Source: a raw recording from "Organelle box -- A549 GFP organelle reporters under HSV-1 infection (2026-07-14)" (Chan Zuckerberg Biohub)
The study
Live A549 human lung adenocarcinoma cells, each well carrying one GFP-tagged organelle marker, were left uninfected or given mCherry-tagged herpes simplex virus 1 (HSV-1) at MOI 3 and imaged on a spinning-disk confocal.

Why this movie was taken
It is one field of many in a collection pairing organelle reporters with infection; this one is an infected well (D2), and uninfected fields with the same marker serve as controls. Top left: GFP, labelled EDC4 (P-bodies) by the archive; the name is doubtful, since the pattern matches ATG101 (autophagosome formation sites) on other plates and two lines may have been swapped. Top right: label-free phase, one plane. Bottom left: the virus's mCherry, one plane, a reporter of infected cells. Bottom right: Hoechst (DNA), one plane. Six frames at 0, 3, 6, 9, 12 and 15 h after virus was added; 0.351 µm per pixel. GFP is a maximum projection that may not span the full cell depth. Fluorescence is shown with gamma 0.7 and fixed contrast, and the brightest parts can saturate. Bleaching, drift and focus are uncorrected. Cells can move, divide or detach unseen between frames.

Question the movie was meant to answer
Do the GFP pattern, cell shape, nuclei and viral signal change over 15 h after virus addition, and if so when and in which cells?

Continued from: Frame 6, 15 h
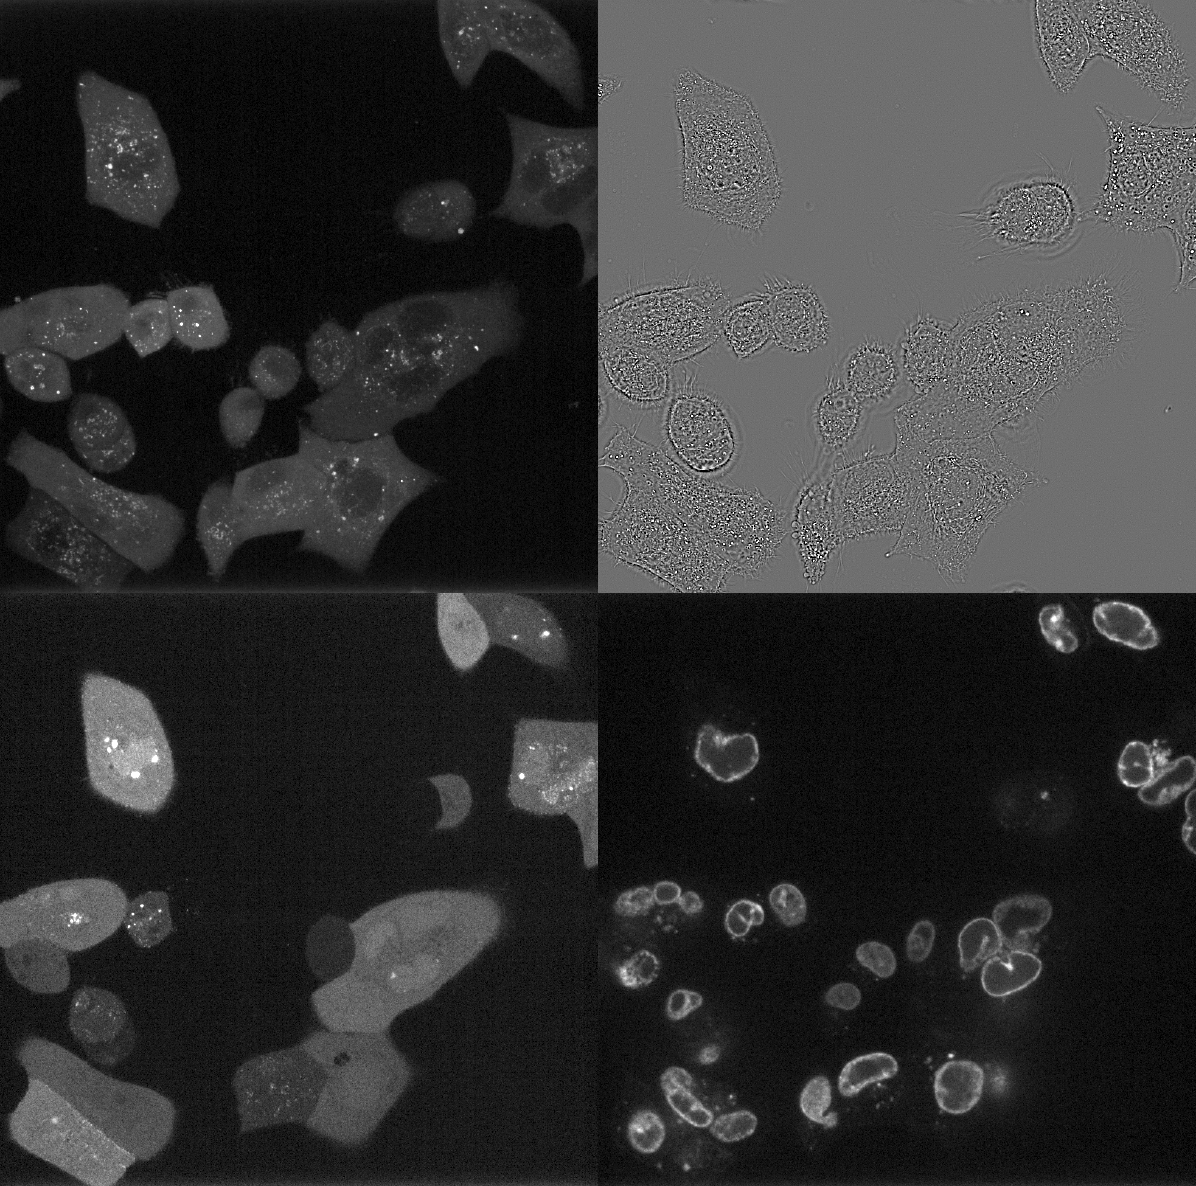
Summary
HSV-1 delivers its genome to the nucleus, expresses genes in a cascade and builds replication compartments that press host DNA to the rim. Here, flat A549 islands at 0 h had contracted and separated by 3 h, when one cell showed both marginated DNA and a trace of mCherry. By 6 h mCherry was visible in a minority of cells, diffuse in some and focal in others, with several more barely positive. By 9 h about a dozen cells were positive, most with rimmed nuclei where in focus, and a binucleate positive cell and its negative neighbour had become one body with three nuclei and even mCherry, probably by fusion; a second pair at lower left probably fused by 12 h. From 9 to 15 h mCherry rose in many positive cells, several formed large foci over or against the nucleus, and new cells turned positive, as late primary infections or by spread. Staggered onset is expected: at a similar dose in Vero cells, reporter onset varied by more than 3 h between cells (PMC5671993). Some contracted cells spread again. Strongly positive cells did not visibly lyse, though other cells condensed or disappeared. GFP puncta persisted in most cells throughout, whether the marker is EDC4 or ATG101.

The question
Largely answered. Viral signal changes clearly: absent at 0 h, a trace in one cell at 3 h, visible in a minority at 6 h, and covering about 53, 70 and 86% of the cell area at 9, 12 and 15 h. Nuclei change too, with clear DNA margination in one cell at 3 h and in most in-focus positive cells by 9 h; such rims are almost absent from two uninfected fields and appear in two other infected ones. Cell shape changes by 3 h in both later-positive and negative cells: cover falls from 58 to 31% by 6 h and stays low, whereas three uninfected fields steadily gain cover. Contraction therefore goes with the infected wells rather than with imaging alone, although a direct effect of the inoculum or of the wells' handling is not excluded. The GFP pattern gives no clear infection effect: overall GFP dims, somewhat as in controls, but puncta keep 5 to 7% of it at a steady density per cell area, as in uninfected cells, and are no sparser in mCherry-positive cells. One rounded negative cell lost most of its puncta. Projection depth, focus and bleaching limit this reading, and the marker's identity remains unsettled.

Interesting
1. The upper-right cell with marginated DNA and the first trace of mCherry at 3 h brightens diffusely through 15 h without obvious mCherry foci, while its neighbour forms them by 12 h. Its infection may stall before assembly, the foci may lie outside the imaged plane, or the neighbour's foci may be clumps of tagged protein, as seen with some capsid tags (PMC3432071). The difference is clear, the cause is not. Z-stacks with ICP8 and capsid staining would test it.

2. The multinucleate cell keeps a sharp mCherry boundary against an adjoining cell from 12 to 15 h, and the two-nucleus body at lower left does the same against a third cell, so contact alone does not cause fusion. Fusion may need enough viral glycoprotein at the surface. I am fairly sure that the large cell is a syncytium, because mCherry passed from a positive to a negative partner and became even, and less sure of the lower-left one; frequent imaging with a membrane dye and mixed cytosolic labels would test it.

3. In the rounded pair at upper centre-right, mCherry fills part of one apparently shared body at 12 h and narrows to a crescent at 15 h. One cell may be wrapping or engulfing another, perhaps a cell-in-cell structure, but overlap in one plane is equally plausible. I have low confidence; membrane-labelled 3D imaging, compared with uninfected wells, would decide.

